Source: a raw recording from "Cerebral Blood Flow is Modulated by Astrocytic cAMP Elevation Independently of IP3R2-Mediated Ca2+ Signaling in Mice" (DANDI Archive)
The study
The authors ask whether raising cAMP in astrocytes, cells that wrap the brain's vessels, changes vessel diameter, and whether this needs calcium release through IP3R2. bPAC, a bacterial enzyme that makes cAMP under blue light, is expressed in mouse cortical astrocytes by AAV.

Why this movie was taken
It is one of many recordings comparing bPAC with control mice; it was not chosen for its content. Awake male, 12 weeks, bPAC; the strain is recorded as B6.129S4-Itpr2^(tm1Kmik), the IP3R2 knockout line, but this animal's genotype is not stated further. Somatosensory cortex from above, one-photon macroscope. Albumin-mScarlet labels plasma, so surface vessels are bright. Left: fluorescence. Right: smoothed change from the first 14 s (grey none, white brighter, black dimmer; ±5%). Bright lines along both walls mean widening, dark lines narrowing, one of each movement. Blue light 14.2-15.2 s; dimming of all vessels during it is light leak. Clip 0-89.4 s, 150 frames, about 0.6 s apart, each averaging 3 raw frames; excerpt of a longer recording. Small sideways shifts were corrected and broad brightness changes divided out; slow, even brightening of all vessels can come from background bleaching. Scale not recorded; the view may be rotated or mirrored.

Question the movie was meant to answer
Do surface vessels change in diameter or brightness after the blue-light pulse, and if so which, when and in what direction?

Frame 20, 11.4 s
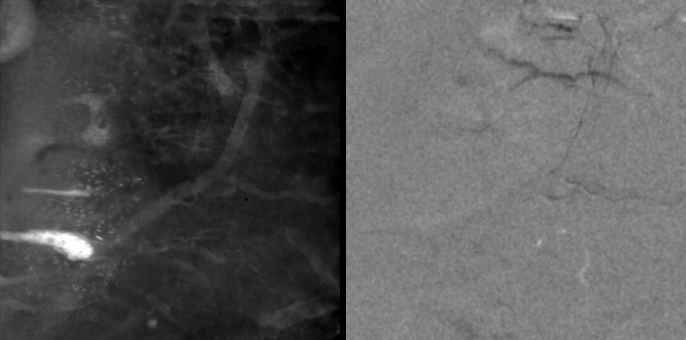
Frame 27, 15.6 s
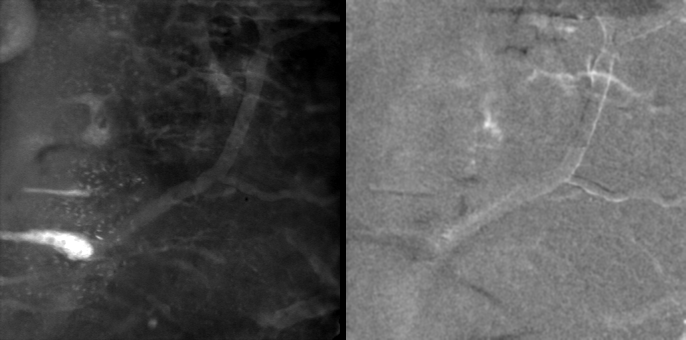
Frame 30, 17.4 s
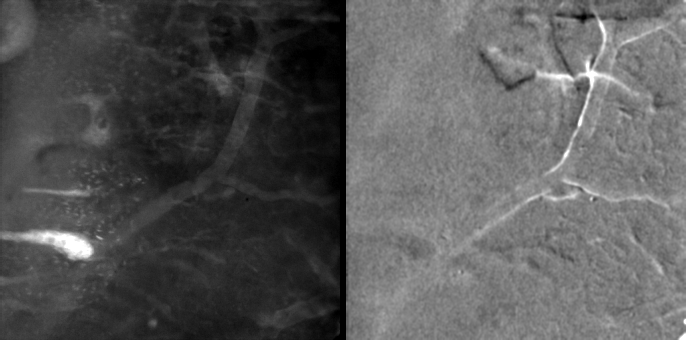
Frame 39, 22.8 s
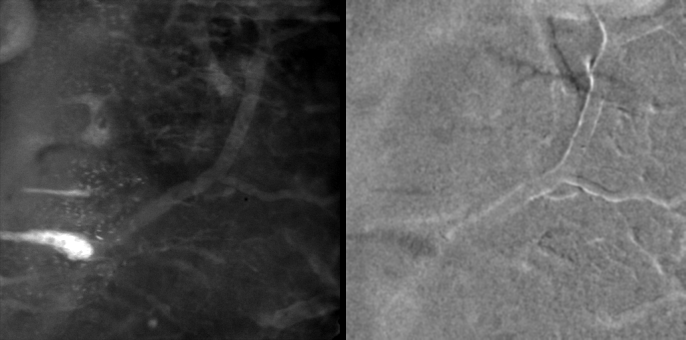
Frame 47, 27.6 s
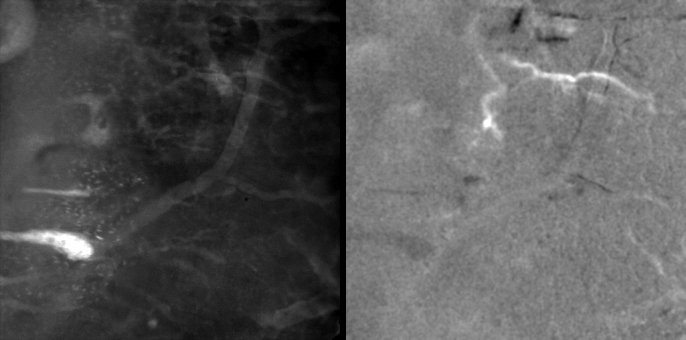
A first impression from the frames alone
The loop arms invert as the crossing vessel empties: dark while it is bright, bright once it clears. Seen in frames: the loop arms are dark beside a bright crossing vessel at 10.2 (before light), 17.4, 49.8, 55.2 and 76.2 s. At 33.6, 55.8 and 80.4 s, just after the crossing vessel clears, the pattern flips. Loop segments, and an arc running on toward a twig beside the trunk, are faintly bright while the crossing vessel is not. The same end pattern appears three times, and at 55.2-55.8 s the flip takes one frame. Established: red cells divide unevenly at branch points, and modelling predicts that small networks can switch or oscillate from this alone. Inference: the loop may be a two-route switch in which plasma-rich and red-cell-rich streams exchange paths, perhaps with flow reversal. The arc may be a bypass channel lying close to the crossing vessel. The notes describe the dark arms but not this repeated ending.

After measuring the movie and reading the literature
Loop arms often darken before a vessel clears
In one awake mouse, a small surface vessel repeatedly turns bright for seconds, probably filled with plasma, and before 6 of its 10 clearances two arms of a side loop turned darker than normal, as if packed with red cells; whether this is red-cell packing or brief narrowing was not tested, and related switching also occurs in control mice.

The decisive tests could not be run: direction of flow, haematocrit, depth and movement were not recorded, raw 0.2 s frames were not available, and the lumen-width test was undecided. Mechanism is therefore open.

What is seen: a thin vessel crossing the upper trunk, with a tortuous limb and a loop at its left, turns bright for seconds and clears ten times in 89 s. Plasma is labelled, so bright probably means fewer red cells. In 7 episodes the lower loop arms, A and B, darken to about -2.5%, over ten times their quiet scatter, beside a bright stem. The upper arm does not. Dips are centred and one-sided, and B is unmoved in the few quiet frames with trunk movement.

Order is a tendency. Six of 7 dark episodes are followed by clearing, against 3.4 for random frames in events (p=0.04, threshold-dependent). Conversely, 6 of 10 clearances follow strongly dark arms. The limb falls as the arms darken in 5 of 7, but only 5 of 8 limb falls bring strongly dark arms, and arms are sometimes dark while the limb is bright. One dark episode, at 76 s, does not clear.

The reported bright ending is weaker. B is above +1.6% at 5 of 10 clearances, but flips from dark to bright in one frame at only 3, one of them small. At two of the reader's three times it was already bright, and the crossing vessel was still 1 to 3% bright. B's excess over all ten is p=0.08. The 'arc' follows the stem and a known twig.

Best explanation, 55%: red cells return through one route of the loop before the remaining plasma is flushed out. Narrowing of the arms is the main rival, because A loses nearly all its resting contrast. A self-switching loop is possible in theory but not needed. Averaging three raw frames could blend plasma and red cells into an apparent one-frame flip, though not into arms darker than either; the 89 s excerpt is 28% of the recording, so counts may not hold for the rest.

bPAC is not needed: one episode precedes light, and 2 of 5 other movies, both controls, show related switching. Events may accompany movement (r=-0.63 with top structures), but that patch contains vessels.

The source paper could not be opened; the record does not mention this. Uneven red-cell partition, stalls and network oscillation are known; nearest opened is the model in PMC9270315. What is left is one loop in one mouse. Two-photon line scans of labelled red cells in both arms, with a movement record, would decide.

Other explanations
1. Brief narrowing or collapse of A and B (about 25%). For: A loses nearly all its quiet contrast (+2.6 to about 0); dural vessels constrict in locomotion. Against: B keeps about half its contrast and C is bright at the same moment. Width test run: the dark change is 6.0 px wide in A and 5.5 in B, the bright change 7.0 and 4.5, so widths do not decide at this resolution.

2. Two-route red-cell switch with path exchange or reversal (about 10%). For: opposite signs in A/B and C; theory allows it. Against: C never swaps with A and B, strict flips are 3 of 10, timing is irregular, no direction data.

3. Movement or focus (about 5%). Against: local shifts at most about 0.6 px, one-sided dips; in 4 non-event frames with trunk shift above 0.3 px, A and B stay within -0.4 and +0.1 (only 4 frames). For: motion and sharpness explain 31% of A and up to 83% of the tail, though some patches contain these vessels.

4. Reference or averaging artefact (about 5%). The first 14 s include events, which makes the crossing vessel look faintly dark when quiet in the right panel; the arms are dark with a quiet reference too. Averaging 3 raw frames can blend a plasma slug and red cells, so the one-frame bright flip could be a mixture; it cannot turn arms darker than either state.

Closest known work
Nearest opened: PMC9270315 (passages), a model of a three-node network with a redundant vessel: several steady states and self-sustained oscillation from unequal haematocrit splitting; cites oscillation in vivo (Kimura 1996) and in vitro (Forouzan 2012). Same: redundant route, changing haematocrit. Different: theory, regular oscillation, no awake surface vessel.
PMC6750893 (opened, passages): cortical capillaries in vivo and simulated; daughter velocities fluctuate in antiphase as red cells alternate at a branch. Different: velocity in capillaries, no seconds-long plasma filling.
PMC4181491 (opened in full, an abstract): most dural vessels constrict in locomotion. Different: diameter only.
PMC11931294 (opened, passages): haemoglobin falls early in draining and meningeal veins at locomotion onset. Different: large veins, no loop.
PMC4764666 (Gao and Drew 2016): tried, not available. PMC12340613 (title and abstract only): capillary stalls in mouse cortex.
Left as new: only the pairing of dark lower loop arms with a bright stem, before 6 of 10 clearances in one vessel.

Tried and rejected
My earlier 'fixed order' claim: narrowed. The shift null in a check was too easy because dark arms occur only within events; a within-event null gives p=0.04 for clearing and the converse is 6 of 10. Separate arc: rejected. Displacement or focus as cause of B's darkness: unlikely. Reference artefact: rejected for the arms. Flip at every ending: not upheld (3 of 10; p=0.08). Need for bPAC or light: rejected (pre-light episode; controls). 16130360 as a repeat: not counted, edge movement. Width test for narrowing: undecided. Cannot be run: raw 0.2 s frames, the rest of the recording, flow direction, haematocrit, depth, locomotion. First script failed; the eleventh search was refused.

